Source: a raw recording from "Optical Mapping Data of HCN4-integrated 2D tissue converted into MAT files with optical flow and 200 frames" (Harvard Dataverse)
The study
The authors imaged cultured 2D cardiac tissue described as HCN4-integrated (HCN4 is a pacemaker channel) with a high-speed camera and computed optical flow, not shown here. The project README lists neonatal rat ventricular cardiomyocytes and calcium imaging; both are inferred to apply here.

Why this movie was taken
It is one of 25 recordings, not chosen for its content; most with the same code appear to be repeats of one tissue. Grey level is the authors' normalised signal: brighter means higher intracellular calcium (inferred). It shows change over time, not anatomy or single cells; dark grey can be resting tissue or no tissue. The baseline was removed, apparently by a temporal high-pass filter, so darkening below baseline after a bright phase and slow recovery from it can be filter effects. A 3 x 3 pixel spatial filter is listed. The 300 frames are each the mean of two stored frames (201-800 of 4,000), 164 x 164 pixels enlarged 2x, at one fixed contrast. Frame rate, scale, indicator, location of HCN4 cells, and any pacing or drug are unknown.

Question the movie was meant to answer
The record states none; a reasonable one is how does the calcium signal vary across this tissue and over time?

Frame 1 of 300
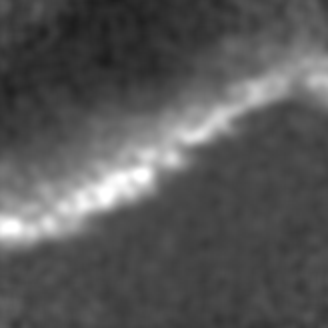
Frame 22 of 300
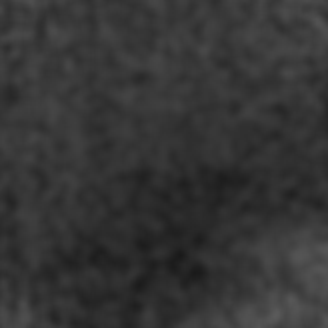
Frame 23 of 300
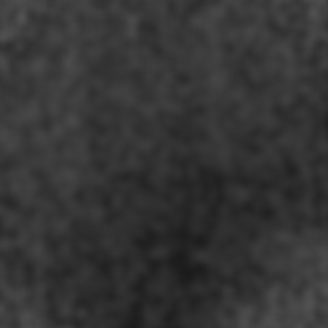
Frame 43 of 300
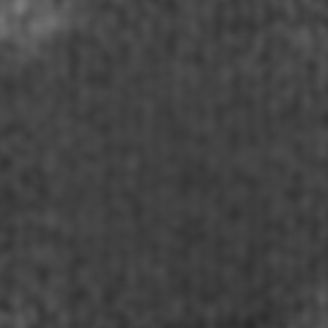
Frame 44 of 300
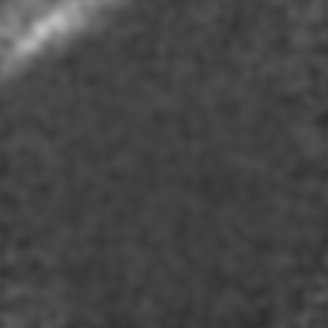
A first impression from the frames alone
A fixed short line of conduction delay makes the same notch in all six waves. Seen: the front bends or splits at one place in every wave. The limb is beginning in frames 1 and 60, and an open notch of baseline cells lies between limb and main front at 120, 180, 240 and 300. Earlier notes report a roughly three-frame stall at about 294-297, with the limb no faster than the main front. Established: poor gap-junction coupling, source-sink mismatch, low excitability or abrupt changes in cell alignment can delay a cardiac wave locally without blocking it. Inference: this is a lasting structural or functional defect and not chance or alternans. It is a candidate site of block at faster rates. Excitation entering from beyond that edge could still contribute to the limb.

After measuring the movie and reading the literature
A fixed delay line depends on wave direction
In this sheet of beating heart cells a short oblique line held up the calcium wave at the same place in all 21 measured beats that came from the upper left, but not in the 3 beats in which another wave also came from the right, so the place is fixed while the delay depends on how the wave arrives.

The wave crossing this heart-cell sheet is held up at one fixed place. In rec1218 the step over 10 pixels across a short oblique line is 4.2-4.55 frames in 4 of 4 complete beats; over all recordings it is 4.14-4.97 in 21 of 21 beats led from the upper left, whichever timing definition is used. Sham sites have a median of 1.95 and a 99th percentile of 3.51. The far bank is latest in mid-line and earlier at both ends, leaving the notch. All four movies are probably one tissue, so this is persistence in one sample.

The strongest test came out partly against a simple fixed line. In rec1230 beats 1-3 a second wave enters from the right edge and the delay is absent in 3 of 3: -1.29, -1.22, +0.92; it is +4.26 from beat 4. The cycle is nearly constant (38 to 36 frames), so wave direction or arrival order matters, not rate. This change is larger than at any of 46 non-overlapping shams. But the profile across the line in those beats is smooth, not a reversed sharp step, and no forward model reproduces the negative value: they give +0.2 to +1.2, and a strong line gives +2.0 to +2.8 in beat 3. I therefore withdraw a two-sided seam as shown. Beats 1-2 ran largely along the line, so they do not test head-on crossing; no wave from below was available.

In rec1218 a 1.3x slow patch alone predicts a step of 2.06 and patch plus line 3.95, against 4.3 observed. A line-like feature is favoured, but the patch removes more of the total misfit than the line does, there are about four parallel bands, and the flank-corrected step is only at the 95th sham percentile. Imposing right-edge arrival without a line gives only 1.75, so collision alone is unlikely, though the field ends there.

The first reader's fixed place and lack of alternans hold. 'One isolated line' does not, and 'site of block at faster rates' is unsupported: the delay is only slightly larger at a cycle of about 38 than at 59 frames, with no failure, assuming equal frame rates. Pair-averaging, the 3 x 3 filter and excerpting cannot make a direction-dependent 4-frame delay, but they limit sharpness and duration.

Seen: a fixed, direction-dependent delay. Untested: its cause, any structural or HCN4 correlate, whether it is slow conduction or block. The record is silent. The nearest opened paper, PMC6438583, already shows block, delay and detour in neonatal rat monolayers; only this instance, followed through a change of leading source, is left as new.

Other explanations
1. Thin symmetric seam or insulating line (about 25%, inside the favoured class). For: sharp step, two-ended filling. Against: fails rec1230 beat 3 and does not produce the negative step in beats 1-2; smooth profile there.
2. Direction-dependent (asymmetric or anisotropic) conduction at the site (about 35%, inside the favoured class). For: 21 of 21 against 0 of 3. Against: only one tissue, waves in beats 1-2 not head-on; no anisotropic local model fitted.
3. Slow heterogeneous patch, no distinct line (about 20%). For: four bands; patch 1.3-1.6x halves the misfit (rms 2.37 to 1.16-1.38), more than the line does (2.37 to 2.06); flank-corrected step only 95th percentile. Against: patch alone predicts 2.1-2.4, observed 4.3.
4. Separate wave from the right edge and simple collision (about 10% as sole cause in rec1218). For: such a wave exists in rec1230 beats 1-3. Against: the right strip in rec1218 conducts at ordinary slowness, mostly downward, and imposing the observed right-edge times without a line gives only 1.75. Some outside contribution is possible.
5. Alternans, rate, imaging artefact (about 5%). Against: no alternation; the change in rec1230 occurs at near-constant cycle (38-36 frames); same pixels change step with wave direction.

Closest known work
Nearest: PMC6438583 (opened in passages): neonatal rat monolayers with many non-conducting cells; activation maps with lines of block, short delays and detours. Same: local delay or block and spread around it. Differs: fibroblast-rich by design, electrode-stimulated; the passages read do not compare one line under two wave directions.
PMC5554264 (opened in passages): neonatal rat monolayers on nanofibres, zigzag transverse propagation. Differs: engineered alignment.
PMC6062105 (opened in passages): Ex293 sheets with micro-obstacles; slowing at branch points, pivoting, collisions. Differs: designed obstacles, not cardiomyocytes.
PMC4452796 (opened in passages): neonatal rat monolayers, several activation sites and a slow region in a re-entry path. Differs: no single line followed from two directions in the passages read.
PMC10920281 (abstract only): myofibroblast coupling alters fluo-8 propagation.
Left as new: only this instance, with one site followed through a change of leading source.

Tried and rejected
- My first reading, that the negative step in rec1230 beats 1-2 demonstrates a symmetric seam, is withdrawn: no model tested gives it, the profile is smooth.
- I had also said local direction predicts the lower bank +1.2 late. That used the whole-patch direction; the gradient at the line itself (-0.18, 0.00) predicts about -0.6 (my arithmetic). The expectation is unsettled.
- Sham ranks: the 600 draws overlap. On 46 non-overlapping sites, 1 of 46 is as low as the line in beat 1 and 0 of 46 in beat 2; 2 and 1 sites are negative.
- First eikonal run: line of 4x in uniform tissue improved bias only from -2.71 to -2.39; the 1000x row was spoiled by scoring the line pixels. Rerun excluding them.
- A pixel-wise slowness map from rec1218 fits rec1218 (rms 0.13, partly circular) and rec1230 beat 5 (0.41), but misses the step in beats 1-3.
- Double-peak map: noisy, beat-variable.
- rec1226 beat 1 correlates poorly over the whole box (0.58) because its upper left is cut by the file start.
- Averaging and processing: each frame is the mean of two and a 3x3 filter is listed. These blur timing by about a frame or a few pixels and could smooth a step or make the weak first hump, but cannot create a 4-frame delay that depends on wave direction. The high-pass filter mainly affects the decay. The excerpt (600 of 4,000 stored frames) limits persistence claims. The recording is a 2D normalised signal; a projection through thickness is not known.

